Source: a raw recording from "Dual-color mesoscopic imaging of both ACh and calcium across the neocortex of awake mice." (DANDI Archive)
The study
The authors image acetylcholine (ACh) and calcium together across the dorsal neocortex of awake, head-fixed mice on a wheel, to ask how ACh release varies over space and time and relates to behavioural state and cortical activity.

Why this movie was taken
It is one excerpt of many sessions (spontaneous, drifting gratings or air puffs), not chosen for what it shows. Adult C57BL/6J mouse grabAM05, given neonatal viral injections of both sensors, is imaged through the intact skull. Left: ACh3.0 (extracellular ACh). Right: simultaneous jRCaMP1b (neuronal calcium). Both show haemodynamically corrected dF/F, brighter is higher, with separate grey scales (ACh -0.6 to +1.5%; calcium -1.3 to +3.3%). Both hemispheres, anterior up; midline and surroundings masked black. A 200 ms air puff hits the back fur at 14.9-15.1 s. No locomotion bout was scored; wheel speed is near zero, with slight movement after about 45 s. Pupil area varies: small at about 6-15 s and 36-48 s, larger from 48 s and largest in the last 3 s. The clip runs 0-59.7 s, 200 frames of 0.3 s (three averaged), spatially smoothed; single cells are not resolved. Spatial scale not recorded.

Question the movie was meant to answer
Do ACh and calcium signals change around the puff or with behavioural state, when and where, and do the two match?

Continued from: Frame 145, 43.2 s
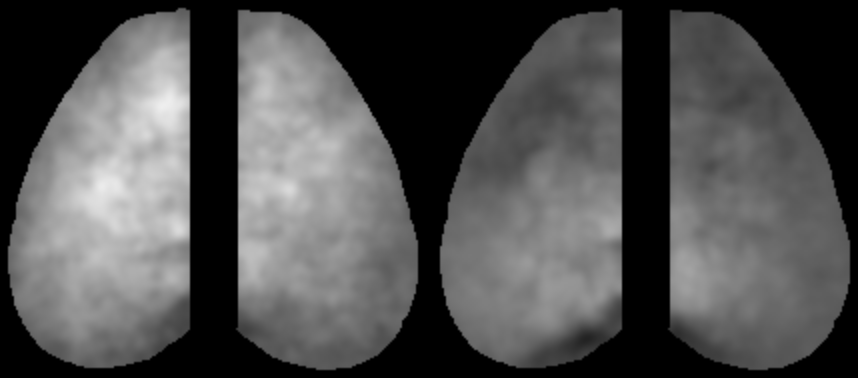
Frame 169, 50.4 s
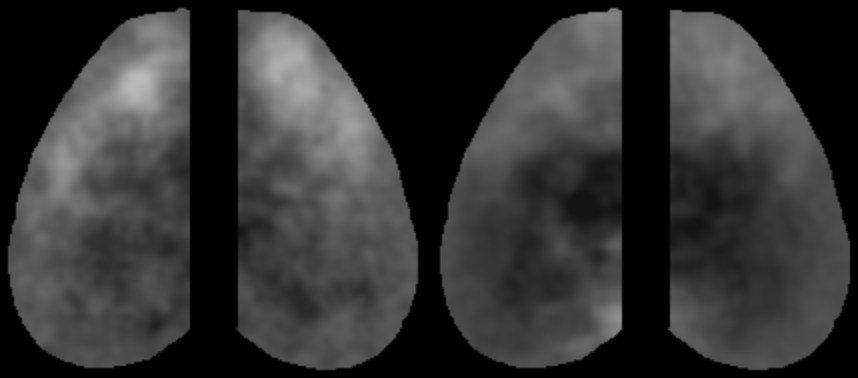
Cortex moves from brief bursts into its largest activation so far, and acetylcholine then lasts longest in frontal areas. First, ACh3.0 lingers in anterolateral frontal cortex on both sides at 43.8–44.4 s while retrosplenial ACh is low. At 46.2 s another joint burst, much like that at 36.6 s, crosses medial and posterior cortex; calcium is below baseline again by 46.8 s.

At 47.1 s ACh rises medially and frontally while calcium is still slightly low, so here ACh leads. Both systems are high by 47.4 s and stay so until about 48.9 s. Calcium peaks at 48.3 s, above 2% even in frontal cortex, and near its ceiling in left parietal cortex; its cortex-wide mean exceeds that at the puff, although clipping hides the puff's true size. ACh peaks in frontal cortex at 48.6 s. The pupil was small on average until 48 s and larger afterwards, which fits work in which ACh leads pupil dilation (PMC13251989).

Frontal ACh remains high at 49.2 s and raised at 50.4 s, with mild frontal calcium, whereas parietal and retrosplenial calcium falls well below baseline. Sustained cholinergic firing with arousal or slight movement is likely. Inhibition after the surge could quiet posterior neurons, but blood inflow probably deepens the trough, especially in its sharp, rounded spots.

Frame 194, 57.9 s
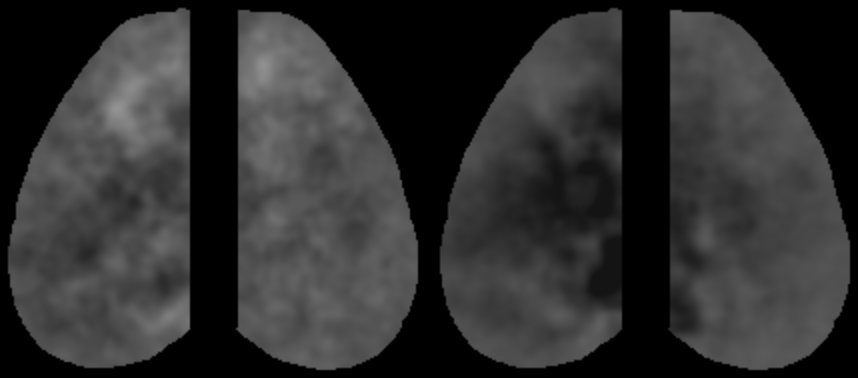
Frontal cortex holds a more active state for several seconds, and a second cortex-wide surge then breaks over it. From 51 to 54 s ACh3.0 stays about 0.3–0.45% above baseline in medial frontal cortex on both sides, well below its 48.6 s peak. Frontal calcium joins from 52.5 s and reaches about 1% by 53.7 s, while posterior calcium recovers. Repeated cholinergic firing with arousal and slight movement probably sustains this, as motor and perhaps orofacial areas become engaged.

At 54.6 s calcium rises everywhere, and at 54.9 s it peaks across both hemispheres, up to 1.9% in posteromedial cortex, with a one-frame, moderate ACh rise. Neurons are thus strongly active with much less ACh than in the earlier bursts. By 55.5 s ACh has fallen, sinking further medially at 56.7 s as the pupil keeps enlarging, so cortical ACh is not simply tracking pupil size.

Calcium then fluctuates, more on the left: it reaches its floor in left medial and parietal cortex at 56.4 s, rises in a left posterior patch at 57.0 s, probably visual, and sinks again by 57.9 s, when ACh is near baseline. Blood absorption should darken ACh3.0 more, so neuronal quieting, movement or a correction error is likelier; the sharp retrosplenial edges favour an artefact there.

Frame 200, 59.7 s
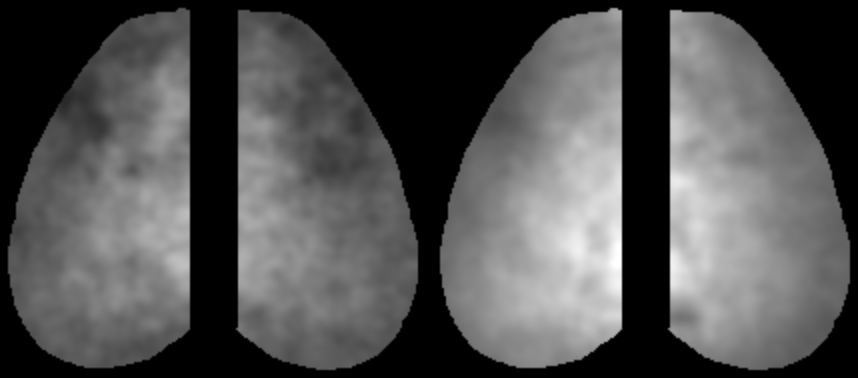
Acetylcholine and neuronal activity each surge in turn as the pupil is at its largest. At 58.5 s cholinergic axons probably fire together: ACh3.0 rises across medial, parietal and retrosplenial cortex on both sides, then nears baseline by 59.1 s. Calcium shows little matching surge, mainly a right frontal patch, and by 59.1 s it is low in left posterior and retrosplenial cortex.

Neurons then lead. Calcium rises broadly by 59.4 s, while ACh stays near baseline, and by 59.7 s it exceeds 2% in medial parietal and retrosplenial cortex, strong but short of the puff. ACh now rises moderately there, but is below baseline in anterolateral frontal cortex, where it was raised at 51.6–54.0 s. A thalamic or movement-related drive could recruit posterior cortex directly, with ACh following through slower release or sensor kinetics.

Much of the 57.9 s calcium trough had lifted within one frame, supporting an artefact. The clip ends during this surge, so its duration is unknown. The two signals often share events, puff included, but neither predicts the other's size or place.

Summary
Basal forebrain axons supply the dorsal cortex with ACh, which tunes how readily neurons respond; acetylcholinesterase then clears it. In this still mouse, ACh3.0 reports mostly brief, bilateral pulses lasting under a second and recurring every few seconds, rather than steady tone. Neuronal calcium shares many of them, mainly in posteromedial cortex: clear joint events came at 1.5, 4.2, 9.3, 28.2, 30.6, 36.6, 39.3–39.6, 41.1, 43.2 and 46.2 s. At 12.0, 18.0, 21.0, 24.6 and 58.5 s ACh rose with weak calcium. The puff drove both signals at 15.0 s, and both had largely subsided by 15.6 s, although the pupil stayed larger for many seconds. The strongest and longest activation was spontaneous, at 47.4–48.9 s, around the time the pupil began to enlarge; frontal ACh then stayed raised until 54 s. Calcium surged again at 54.9 and 59.7 s with modest ACh. Abrupt calcium drops and midline troughs may include movement or residual blood signal.

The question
The movie answers this partly. Both signals clearly rise at the puff (15.0 s) in both hemispheres and largely subside by 15.6 s: calcium is strongest posteromedially, while ACh also fills medial frontal cortex. This is one trial, and similar maps appear without a puff (4.2, 36.6, 46.2 s). The link to state is mixed. Frontal ACh stays raised as the pupil enlarges (48–54 s), but average ACh does not rise during the larger pupil that follows the puff (about 18–27 s), bursts occur with a small pupil (12.0, 36.6 s), and over the whole clip ACh averaged in 3 s bins hardly follows pupil area. Running cannot be tested. The cortex-wide signals match fairly well in time (correlation about 0.7) but poorly in place and size. When they differ in time, calcium more often comes first (9.0, 27.9, 39.3, 59.4 s), though not always (11.7, 47.1 s). Saturation, 0.3 s sampling, sensor kinetics and possible artefact limit claims about lead and amplitude.

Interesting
First, ACh covers the whole medial strip, frontal cortex included, while calcium is concentrated posteromedially: at the puff, medial frontal ACh nearly equals retrosplenial ACh, but frontal calcium is about a quarter of posterior calcium. Cholinergic subgroups may favour frontal cortex, or sensor expression may differ. I am fairly sure of the pattern and unsure of the cause. Imaging cholinergic axon calcium alongside a ligand-insensitive ACh sensor would test it, and is needed because activity-independent GFP can change as much as some sensors through blood absorption (PMC12119086).

Second, bursts approaching the puff in size occur with a small pupil and no running. Resting mice make frequent brief whisker twitches (PMC10238096), and ACh rises sharply after facial twitches, a signal absent in GFP controls (PMC13251989), so hidden twitches are a leading explanation; an internally generated drive is another. I am sure the events recur, and similar ones appear in other recordings, but their origin is open. Face and body video, muscle recording and basal forebrain silencing would help.

Third, calcium falls below baseline while ACh is still raised after at least seven events (for example 4.8, 9.6, 28.8, 37.2, 39.9, 43.5 and 46.8 s). ACh may outlast the activity and change how the cortex answers the next input, or the sensor may unbind slowly. I am fairly sure of the order and unsure of its meaning. Faster imaging, acetylcholinesterase inhibition and probe stimuli timed to this window would separate these.

